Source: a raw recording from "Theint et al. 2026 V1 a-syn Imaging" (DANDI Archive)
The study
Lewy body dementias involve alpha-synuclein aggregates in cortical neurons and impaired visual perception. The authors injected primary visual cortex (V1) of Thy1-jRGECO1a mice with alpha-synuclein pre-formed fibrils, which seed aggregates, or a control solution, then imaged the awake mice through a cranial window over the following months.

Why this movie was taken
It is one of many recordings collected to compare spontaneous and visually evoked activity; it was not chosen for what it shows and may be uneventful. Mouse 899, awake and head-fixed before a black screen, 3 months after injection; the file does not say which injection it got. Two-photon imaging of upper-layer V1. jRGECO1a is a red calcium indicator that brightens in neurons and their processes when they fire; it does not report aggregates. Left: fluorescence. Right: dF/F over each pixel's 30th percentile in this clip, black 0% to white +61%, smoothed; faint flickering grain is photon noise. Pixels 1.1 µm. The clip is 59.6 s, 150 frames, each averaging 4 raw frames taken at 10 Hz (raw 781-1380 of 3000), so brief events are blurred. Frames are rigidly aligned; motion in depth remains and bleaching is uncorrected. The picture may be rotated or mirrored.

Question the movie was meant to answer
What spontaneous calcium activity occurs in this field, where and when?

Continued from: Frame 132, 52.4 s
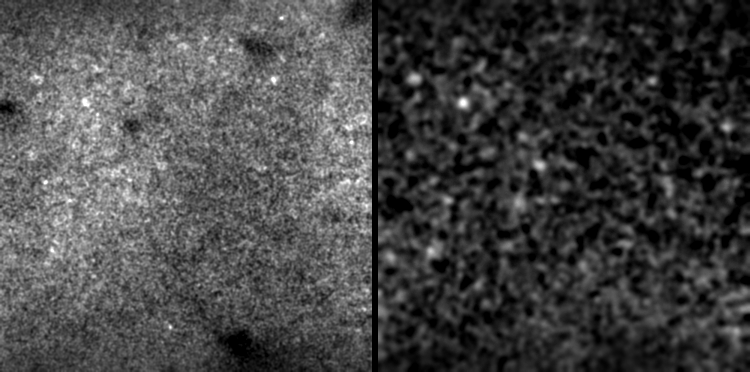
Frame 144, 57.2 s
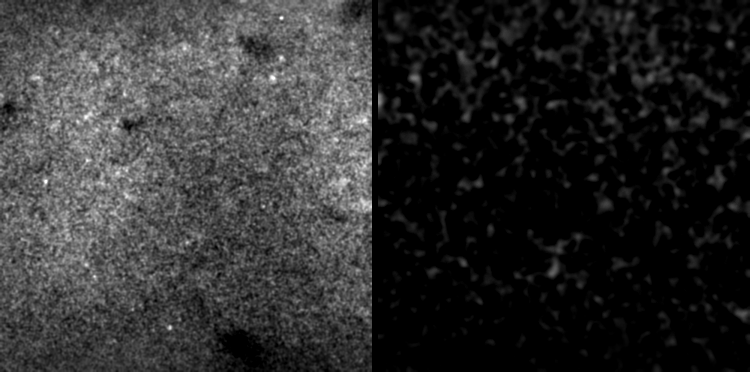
Local activity concentrates in the cortex away from the large vessel before the whole field falls low again. The strong element from 52.4 s is still raised at 52.8 s and near quiet by 53.2 s. The neuropil on its side then rises to about 9% above baseline at 54.4-54.8 s, while the large vessel's side stays within a few percent of baseline, and several cells light up there, so neighbouring neurons may share input. The large vessel's side is not silent: one element at its edge is active from 52.8 to 55.6 s. The fine tissue pattern shifts slightly at 52.8-54.0 s and returns, so brief refocusing may have added to some of the early changes.

Two soma-sized cells follow different courses in fixed places. The weaker neighbour from 52.4 s fluctuates at a raised level, peaks at 54.4 and 55.6 s, drops at 56.0-56.4 s and partly returns at 56.8 s. The other rises from 54.0 s, peaks at 55.2 s, weakens at 55.6 s, is strong again at 56.0-56.4 s and fades by 56.8-57.2 s. Their opposite changes around 55.6-56.0 s favour separate, repeated firing over one shared surge.

By 57.2 s most neuropil is below baseline, lowest toward the large vessel, probably because shared drive wanes.

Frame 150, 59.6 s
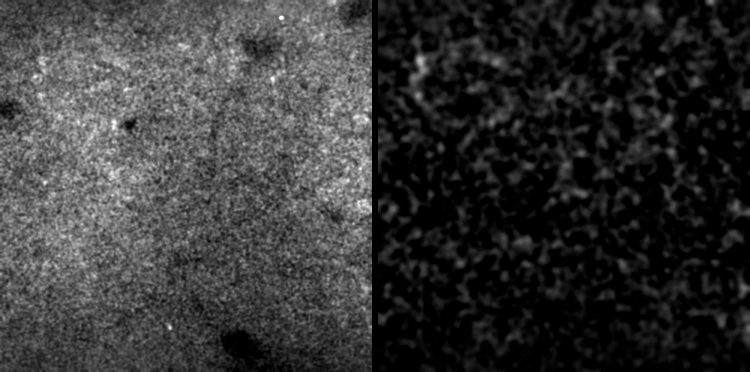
The cortex sinks to one of its deepest lows, then climbs slowly back to baseline as a few local signals appear. Nearly all the neuropil is below its own baseline at 57.6 s, about 9% on average and most toward the large vessel; it is still 6% below at 58.0 s and 2% below at 58.4 s, reaching baseline only by 59.6 s. Reduced and then slowly renewed drive fits this gradual course, and the vessels and fine tissue pattern give no sign of displacement.

Away from the large vessel, one compact element is already raised at 58.4 s, peaks at 58.8 s and then weakens in place, with about half its signal left at 59.6 s while the neuropil holds or rises. That course fits a brief burst in a cell body or thick dendrite, followed by tapering activity. A second element about 60 µm away rises with it at 58.8 s and persists, and a third strengthens over 59.2-59.6 s as local neuropil recovers. Shared input to this patch of cortex is plausible. Beyond the large vessel, another element is raised at 58.0-58.4 s, before the others, so activity is scattered even at the low. The clip ends before the last signals decay.

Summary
In this thin slice through upper-layer V1, mainly excitatory neurons report calcium through jRGECO1a. Spikes, and in dendrites synaptic and local regenerative events, let in calcium. Most signal comes from unresolved neuropil; the larger active elements, some 10-14 µm long and often ring-shaped, are probably cell bodies, and the smallest may be off-centre somata or thick dendrites.

With only a black screen ahead, activity was sparse, scattered and continuous. Several cells were already active at 0.0 s. One edge cell wound down by about 9 s, another by about 15 s, and an element on the opening streak stayed raised from about 2 to 28 s before declining. Brief bouts, often about a second long, followed elsewhere to the end of the clip. Two cells about 190 µm apart fired together near 12.4, 17.2, 25.6 and 40.0 s. The neuropil rose broadly at 25.2 s (14%) and most at 27.6 s (30%), and was lowest at 19.6 (-11%), 26.0, 46.0, 50.4 and 57.6 s. By 59.6 s activity was modest.

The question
The movie answers much of it. Cells were active across the field, several repeatedly in one place. Clear rise and decay in place, independent of the neuropil, is seen at 17.2, 28.8-30.0, 33.2-35.2 and 40.0-41.6 s.

The field-wide swings are probably mostly shared calcium signals. Static puncta did not brighten with them, vessel outlines held within noise, and some cells stayed bright in the lows. Falls within 0.4 s are expected, because signal in Thy1-jRGECO1a lines halves in 0.11-0.18 s (PMC6181368). One small lasting change in the fine tissue pattern, at 27.6-28.0 s, and a brief one at 52.8-54.0 s do suggest slight movement, so cells that start or stop then are uncertain. Synchrony below 0.4 s, spread, spike counts and the source of the shared drive stay open. No effect of alpha-synuclein can be judged.

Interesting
1. Two distant cells repeatedly fired together (correlation 0.70, above every time-shifted comparison), although one also fired alone at 36.8 s. Shared input or a local assembly could explain this. Confidence is fairly high for the coincidence, low for the mechanism. Faster imaging over the full recording, and responses to gratings, would test it.

2. One element kept raised calcium for about 26 s through neuropil highs and lows, then faded over 28-31 s. A persistently firing cell is likely, but its end overlaps the slight focus change. Confidence is moderate. Volumetric imaging with a calcium-insensitive structural channel would separate the two.

3. The two largest rises, 25.2 and 27.2-27.6 s, came close together, and the second coincided with the tissue shift. A movement of the mouse with a change in arousal might link them. Confidence is low. Pupil and locomotion recording would test this.

4. Several static puncta about 4 µm across stayed bright without following calcium. They could be jRGECO1a accumulated in lysosomes, reported in other work (PMC4846379, PMC6181368), or autofluorescence. Persistence is fairly certain, identity a guess. LAMP1 staining and unlabelled littermates would test this.

